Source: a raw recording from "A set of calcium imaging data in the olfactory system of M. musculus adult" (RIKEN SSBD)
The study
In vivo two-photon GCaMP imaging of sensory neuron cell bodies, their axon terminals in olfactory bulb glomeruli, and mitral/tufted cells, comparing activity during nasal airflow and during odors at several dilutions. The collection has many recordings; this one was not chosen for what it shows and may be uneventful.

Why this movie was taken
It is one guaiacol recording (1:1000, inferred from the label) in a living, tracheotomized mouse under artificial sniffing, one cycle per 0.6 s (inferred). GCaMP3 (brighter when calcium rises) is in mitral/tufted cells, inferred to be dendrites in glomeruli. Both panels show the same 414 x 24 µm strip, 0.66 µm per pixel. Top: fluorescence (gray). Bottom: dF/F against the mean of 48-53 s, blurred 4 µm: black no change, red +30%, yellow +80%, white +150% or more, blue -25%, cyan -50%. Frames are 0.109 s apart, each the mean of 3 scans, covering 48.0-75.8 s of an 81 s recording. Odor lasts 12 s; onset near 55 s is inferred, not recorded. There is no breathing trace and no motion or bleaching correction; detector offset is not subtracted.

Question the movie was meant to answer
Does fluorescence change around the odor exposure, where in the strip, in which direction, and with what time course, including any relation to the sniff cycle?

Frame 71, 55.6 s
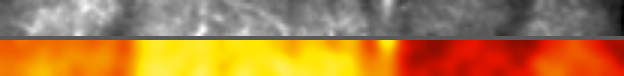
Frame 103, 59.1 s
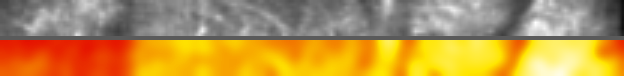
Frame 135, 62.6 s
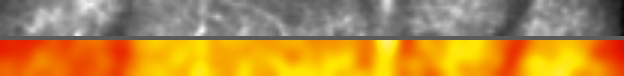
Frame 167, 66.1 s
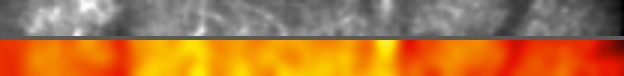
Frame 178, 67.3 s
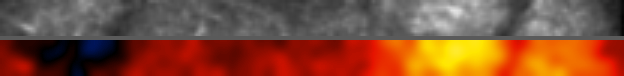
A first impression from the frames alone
Early and late glomeruli alternate within each sniff, and the late rhythm appears only with odor. Seen: at 66.1 s early dendrites peak while late ones are low, and at 66.4 s this reverses; similar reversals recur at 71.2, 71.8 and 72.4 s. The late areas had under 2% rhythm before odor, and their pulse fades as their calcium relaxes. Inference: delayed sensory input, dominance of mitral over tufted dendrites, or inhibition triggered by each early burst could all give a half-cycle offset. The late highs begin after early calcium is already falling, but GCaMP3 kinetics prevent a causal reading.

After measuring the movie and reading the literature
Neighbouring smell units alternate within each sniff
During a smell, one part of a strip of mouse olfactory bulb brightens with every sniff while neighbouring parts dim, in all four recordings of this one place, but whether those parts are driven late or briefly silenced cannot be told from these movies.

What cannot be tested comes first: these movies hold one strip, one odor and one sniff period, with no airflow trace, no depth reference and no drugs. They can show timing, not cause.

Air passes through the nose once every 0.6 s (inferred; the measured rhythm is 0.6 s), and mitral/tufted dendrites follow it. Two early zones pulse with each sniff before, during and after guaiacol. Two late zones are nearly flat before odor, climb over about a second, and then pulse in counterphase. During odor each late zone was inverted in 16 of 16 sniffs in each of four movies; before odor the score was 8 of 40 for one and 2 of 40 for the other. The swing is 35% of baseline in early zone B and 16-18% in the late zones, 170 to 184 degrees apart. Inversion scales with local odor response.

In-plane movement is at most 0.1 µm. A detector artefact should invert the late zones whenever the early zones pulse equally; before odor it does not, after odor it does. Averaging three scans and blurring cannot invert one zone against another in the same frame. Depth motion is unmeasured but should not depend on odor.

Details to change: the rhythm outlasts odor by over five seconds in zone D; late minima and early maxima coincide within about 25 ms, less than a frame; the late zones differ in onset.

The cause stays open. Zone C rises slowly and falls fast in four of four movies; zone D's asymmetry is weak. That rejects a brief delayed pulse for C, but a toy model fits either a 40% interruption or a 55-60% drive. As B collapses at offset, C climbs above its in-odor peaks in four of four movies, marginally in one, which favours release from suppression; D does not. Against suppression by B, over the next two sniffs B's rhythm falls to 2-5% while D stays inverted at 8-14% in four of four; zone A still pulses at 9-14%. I put long late drive at about 0.5, suppression of any source at 0.4, and suppression by these early zones at 0.15-0.2.

Different sniff phases among mitral and tufted cells are established, as is inhalation-linked suppression visible on raised activity; glutamate imaging points to the input for much suppression. The probable source paper, on phase coding, could not be read. This is a clean, repeatable case of a known kind.

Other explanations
(a) Sniff-locked suppression of odor-raised activity, any source: about 0.4; imposed by the visible early zones: about 0.15-0.2. For: C rises slowly and falls fast (332-342 ms rise, intervals above 300 ms in 4/4), which a 40% off-period fits; C rebounds at offset in 4/4. Against: the same waveform fits long drive; D's asymmetry is weak (interval clearly above 300 ms in only 1/4, and overlapping B's in the main movie); D has no rebound in 4/4; D's rhythm keeps 8-14% after B's falls to 2-5%. Zone A still pulses at 9-14% then, so early zones are not wholly silent.
(b) Depth motion: about 0.03. z cannot be measured in one plane. Against: no inversion before odor, tracheotomy (metadata), whole zones with one sign.
(c) Detector sag or line offset: about 0.01-0.02. Against: with similar early rhythmic light (main 1641 before, 1910-2044 after), D goes from +1.5% to -5.4 and -4.1% of F; amplitude is not uniform along the line (antiphase/dF 0.11-0.13 in most of C and D, 0.06 in the gap).
(d) Scattered light: less than 0.01, wrong sign.
(e) Processing: averaging 3 scans, blur, or 8-bit display. It lowers amplitude and limits timing, but cannot invert one zone against another recorded in the same frames; saturation is at most 0.13% of pixels in C, D or B in the main movie. Inversion is also seen without the moving-average detrend (polynomial fit). The excerpt covers 48-75.8 s only.

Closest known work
Nearest opened: PMC7378796, two-photon GCaMP6f and patch recordings: tufted and mitral cells prefer different sniff phases, mitral cells weakly and dispersed. Same: divergent phase among output neurons. Differs: cells by type, mainly without odor; here adjacent zones, during odor.
PMC6597857 (opened): artificial inhalation, varied mitral/tufted latencies, and inhalation-linked suppression visible only on raised activity. Differs: 0.25 Hz inhalation, cells.
PMC8059884 (opened): diverse inhalation-linked glutamate drive; suppressive calcium responses nearly always accompanied by suppressed glutamate, which favours an input origin.
PMC8578712 (opened): blocking presynaptic inhibition or multisynaptic excitation hardly changes glutamate timing.
PMC10957668 (opened): review; mitral and tufted cells fire at different respiratory phases.
PMC5179112 (abstract only): respiratory excitation followed by inhibition.
Iwata et al. 2017: not open, not read.
Left as new, against opened papers only: near half-cycle counterphase between neighbouring zones that appears with odor and outlasts it, and C's rise at offset.

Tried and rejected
In-plane motion, uniform line offset, gain sag and brief delayed pulse were tested and not supported; the last is firm for C only. Waveform asymmetry cannot separate suppression from long drive. My first draft said late and early rise intervals did not overlap in the main movie; for D they do (288-334 vs 274-292). My first draft preferred suppression; the added test of the sniffs just after offset counts against B as the source, so I lowered it. Alignment to the last B peak in a check picked wrong times in three movies and was replaced. A check failed and was rerun as 14. A check's printout was cut in the third movie.

